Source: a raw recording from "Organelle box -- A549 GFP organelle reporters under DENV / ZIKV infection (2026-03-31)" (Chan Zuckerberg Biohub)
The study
Live A549 human lung adenocarcinoma cells, each well carrying one GFP-tagged organelle marker, were imaged in 3D every 6 h on a spinning-disk confocal, either uninfected (two wells) or after adding Dengue or Zika virus. Filming began a few hours after virus was added to the infected wells; no dose is given.

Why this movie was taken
It is one field of uninfected control well B3, one of 17 control fields with this marker (wells A3, B3), against 9 Dengue and 9 Zika fields. It was not chosen for what it shows. Left: GFP-tagged EEA1 (early endosomes), maximum projection that may not span the whole cell depth, reduced in size, gamma 0.7, fixed contrast; the brightest parts can saturate. Right: label-free phase reconstructed from brightfield, one plane. Only 4 frames, at 0, 6, 12 and 18 h after the first; 0.352 µm per pixel, each panel about 210 µm wide. Cells can move, divide or detach unseen between frames. No correction for bleaching, drift or focus. No nuclear, membrane or infection channel is shown.

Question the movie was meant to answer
Without virus, how do the EEA1 signal and the number, shape and arrangement of the cells compare across the four time points, as a baseline for the infected wells?

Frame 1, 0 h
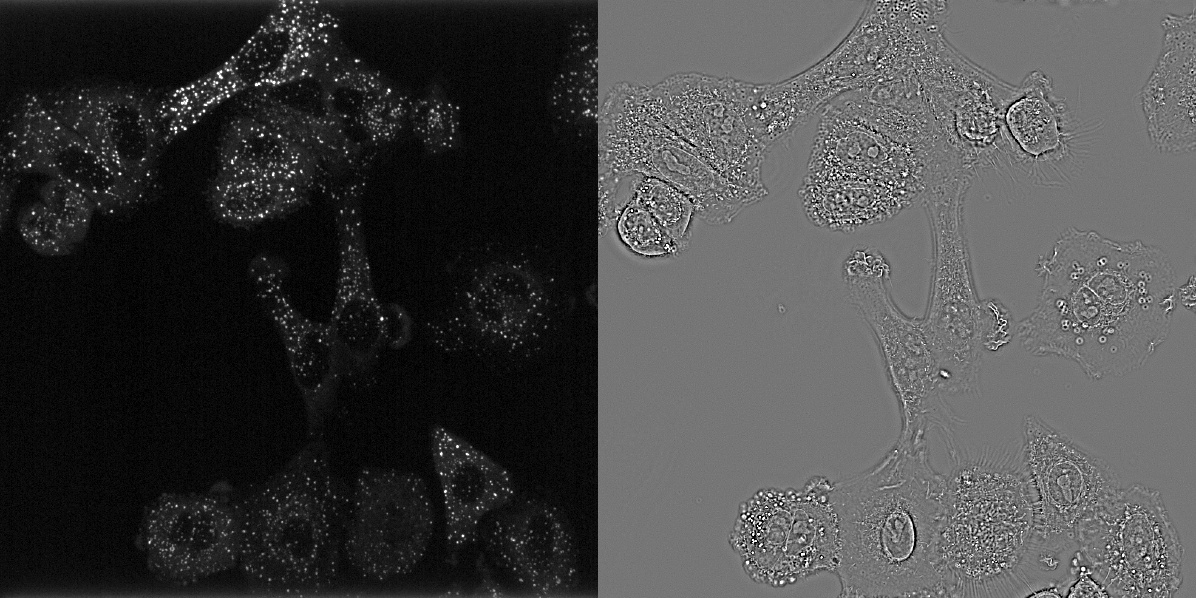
These A549 lung carcinoma cells maintain a dispersed population of early endosomes, the sorting stations for newly internalised membrane and fluid, which GFP-EEA1 marks. From other work, EEA1 cycles between cytosol and membrane: it binds active Rab5 and, through its FYVE domain, the lipid PI3P, then tethers endosomes so they can fuse, before cargo is recycled or sent on toward lysosomes. In other cell lines Dengue and Zika particles reach Rab5-positive endosomes (PMC2592694, PMC7069030), so this uninfected well shows how the pathway and the cells change with growth and time alone.

At the start, EEA1 sits on many separate puncta scattered through the cytoplasm and largely absent over the nuclei, above a faint haze that is probably the unbound cytosolic pool. No cell shows one dominant cluster or grossly swollen EEA1-positive compartments. An elongated cell in the upper group has much brighter puncta than its neighbours, most likely from uneven reporter expression, though cell thickness could contribute.

The culture is sparse, with roughly twenty-five cells in loose islands joined by long, stretched cells and just over half of the field covered. Some cells are probably dividing. In the lower group a broad, granular cell ringed by retraction fibres shows no nuclear outline, and its EEA1 puncta are unusually dim over a haze that also fills the cell centre, which suggests mitotic entry, though no chromosomes can be resolved. Two touching compact cells at the upper group's edge, also trailing fibres, could be new daughters. Both stretched cells carry a folded membrane patch, probably ruffling, with little more than diffuse EEA1. A flat, apparently binucleate cell, set apart from the main islands, holds ring-like vesicles or droplets around its paired nuclei, so even uninfected cells vary.

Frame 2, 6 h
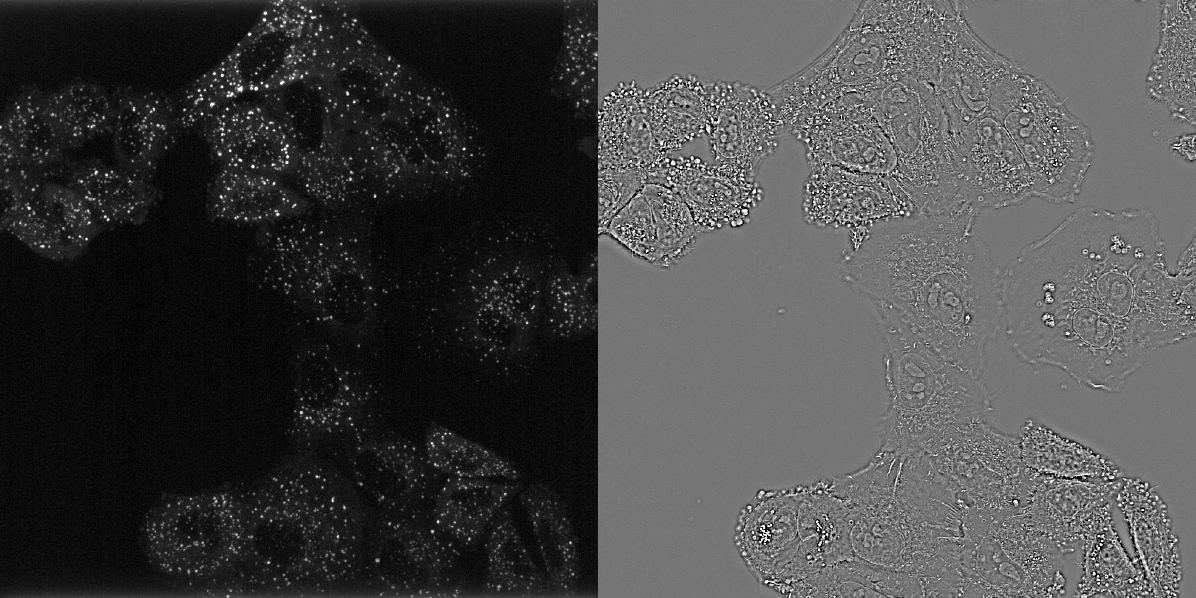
The cells are spreading, joining up and probably dividing while their early endosomes stay in the same dispersed state. The stretched cells between the islands appear to have become broad and flat, linking the upper and lower groups. Where two compact cells with retraction fibres sat at the upper group's edge, two flat cells with closely apposed nuclei now share a smooth, thin margin. This fits daughters respreading after mitosis, or slow attachment, and argues against dying cells, though identities are uncertain across 6 h. Where the lower group's granular cell lacked a nuclear outline, flat cells with clear nuclei and ordinary puncta now lie, as expected if it finished mitosis, although neighbours could have moved in. The left group went the other way, into more compact, granular-edged cells around a small gap. It seems to hold more cells, possibly through division or arrival.

EEA1 remains on separate puncta around the nuclei, without a dominant cluster. Puncta are sparser in the upper of the two newly flattened bridging cells, probably because the same endosomes cover more area, but little changed in density in the lower one. The bright elongated cell's area is also less densely packed and somewhat dimmer, so its thickness may have mattered too.

The binucleate cell has extended a wide lamella and touches a neighbour on its outer side; its vesicles or droplets now lie in fewer groups.

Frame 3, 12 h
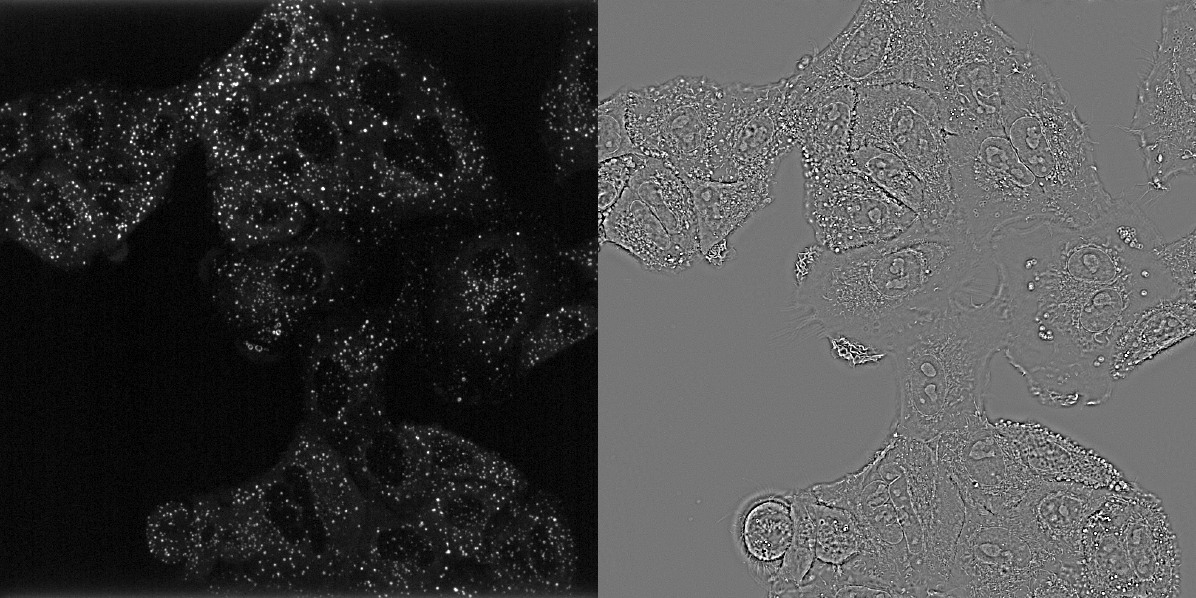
One bridging cell between the upper and lower groups now appears to be taking fluid in by macropinocytosis. At a dense, folded patch on its edge and just inside it, GFP-EEA1 outlines several hollow rings about 2 µm across, unlike the puncta elsewhere. Macropinosomes are known to form where ruffles close, and their PI3P recruits EEA1 (PMC4179697); locally enlarged endosomes are an alternative. Folded patches elsewhere, including another on this same cell and one on the left group, are probably ruffles or contracted margins and carry mainly the diffuse EEA1 pool. Uninfected cells can therefore make a few large EEA1 compartments, so such rings alone would not indicate virus.

Elsewhere EEA1 puncta remain separate. In the binucleate cell they concentrate around and between the two nuclei, at roughly three times the density of its periphery, a loose gathering of small endosomes rather than one mass. The left group has flattened, closed its gap and broadened its contact with the upper group, so its compaction was reversible. The binucleate cell now meets the bridging cells.

At the lower group's outer edge, a cell has rounded up to about 16 µm across, trailing retraction fibres. Short rod-like bodies lie at its centre without a nuclear outline, so it is probably in mitosis. Its EEA1 puncta stay bright and lie mostly around that centre, so its early endosomes have kept their EEA1.

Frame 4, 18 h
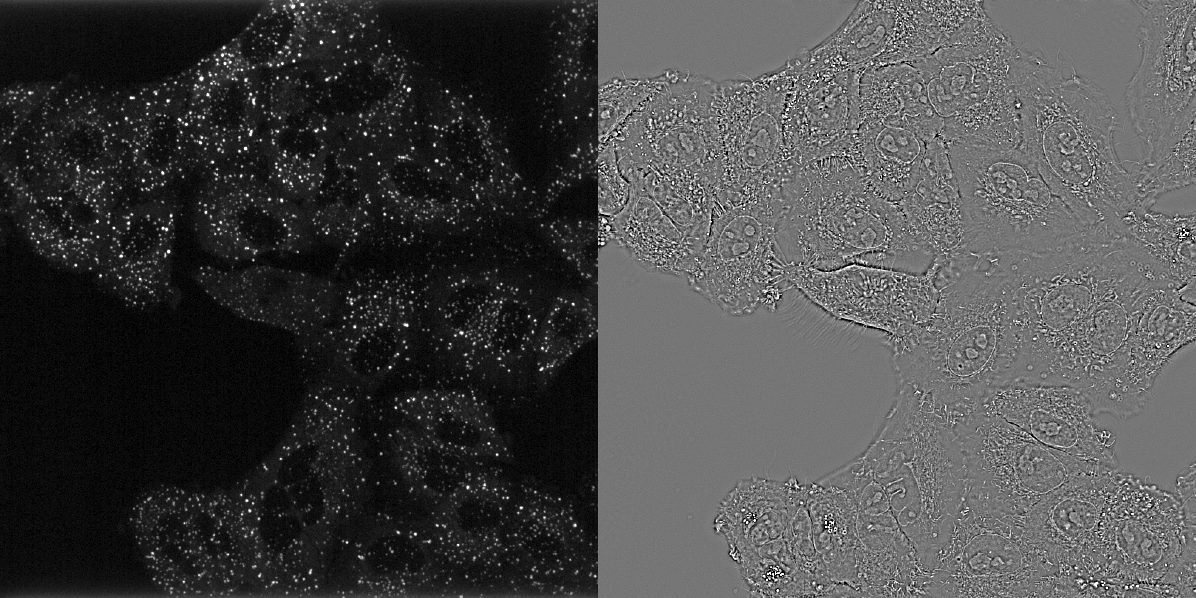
A cell is in mitosis where the bridging cell's ring-bearing sheet lay, and it is probably that same cell, although its identity is uncertain after 6 h. Rod-like chromosomes radiate from its centre with no nuclear envelope around them, the rosette expected in prometaphase. Its body has drawn in to a narrow, granular shape, leaving retraction fibres at the free edge and a gap toward the upper group. Cells entering mitosis are known to disassemble focal adhesions, pull in their margins and stay anchored by such fibres (PMC9106588), so this contraction is best read as mitotic rounding in progress.

Its early endosomes differ from those of its neighbours. The brightest puncta have less than half their neighbours' intensity, while the haze is no stronger than theirs and fills the cell, with puncta scarce around the chromosomes. Some EEA1 has probably left membranes or spread over smaller endosomes, though a thicker cell would also hide puncta out of plane. In other human cells, Rab5 endosomes on the mitotic spindle carry less EEA1 than those in the surrounding cytoplasm (PMC6163544). No rings remain, which fits transient macropinosomes but could also reflect mitotic remodelling.

At the lower group's edge, the round cell is gone. Two abutting nuclei, each with its own cluster of dense granules, lie there in flat cells, so it probably divided and its daughters respread.

Elsewhere the islands continue to merge and flatten, and the binucleate cell keeps its paired nuclei but only a few small, faint droplets. EEA1 puncta stay dispersed, with loose groups beside one upper nucleus and between the paired nuclei. In this field, endosome organisation is stable between divisions and shifts in some dividing cells.

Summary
These A549 cells keep a dispersed early-endosome network running while they spread, divide and merge into a more nearly continuous sheet. From other work, GFP-EEA1 binds endosomes carrying active Rab5 and PI3P and tethers them for fusion; the puncta are this membrane-bound pool, and the haze is probably cytosolic EEA1. At 0 h, loose islands were joined by stretched cells, one elongated cell had especially bright puncta, and one granular cell without a nuclear outline was probably entering mitosis. By 6 h, bridging cells had flattened, the upper group's edge had respread, and nucleated flat cells lay where the granular cell had been, while the left group had become compact. By 12 h, the left group had flattened again, one lower cell had rounded, probably in mitosis, and hollow EEA1 rings lay at a folded cell edge. By 18 h, paired nuclei lay where the round cell had been, the islands had largely merged, and a cell in prometaphase, its chromosomes visible in phase, occupied the former ring site, where no rings remained. Puncta stayed separate throughout, but were dimmer in some dividing cells.

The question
The movie answers this partly. All four frames show separate EEA1 puncta with no dominant cluster. Their density (about 5 to 6 per 100 µm² of cell) and typical brightness barely change; very few points saturate, but uncorrected bleaching and focus limit the comparison. The exceptions are local: loose perinuclear groups, especially in the binucleate cell, rings at 12 h, and dim puncta in the probable mitotic cell at 0 h and the prometaphase cell at 18 h. The field goes from roughly twenty-five cells to between thirty-five and forty, and cell cover rises from about 53 to 77%. Without a nuclear marker the counts are approximate, and division and arrival cannot be separated, but at least one cell is dividing at 18 h. Comparing 0 with 18 h shows fewer gaps and more contact; 6 and 12 h show that compaction and rounding can reverse. One field cannot define the control range, and mitotic cells should be scored separately when infected wells are compared.

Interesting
1. EEA1 rings at the folded edge at 12 h could be macropinosomes or enlarged endosomes. I have moderate confidence in macropinocytosis: the later retraction fibres are explained by mitosis, so they no longer argue for a contracting margin at 12 h. Fluorescent 70 kDa dextran with minute-scale imaging, with and without EIPA, would test it.

2. The prometaphase cell at 18 h has dim puncta and proportionally more diffuse EEA1 than its neighbours, as does the probable mitotic cell at 0 h. A retracting cell with condensed chromosomes in another control well also has dimmer puncta than its neighbours, there over a stronger haze. EEA1 may partly leave membranes early in mitosis, for example through reduced PI3P or Rab5 activity. Confidence is moderate for the association and low for the cause: thickness could contribute, and the fully rounded cell at 12 h kept bright puncta. The full z-stack, a chromosome label, a PI3P probe and a cytosolic volume marker would separate these explanations.

3. The apparently binucleate cell seems to keep paired nuclei while its prominent droplets become fewer by 12 h and only a few faint ones remain by 18 h. It may have failed cytokinesis and then consumed lipid or cleared vacuoles. I am moderately sure of the droplet loss, but less sure of its cause. Nuclear and membrane labels, BODIPY, LysoTracker and faster imaging would test this.

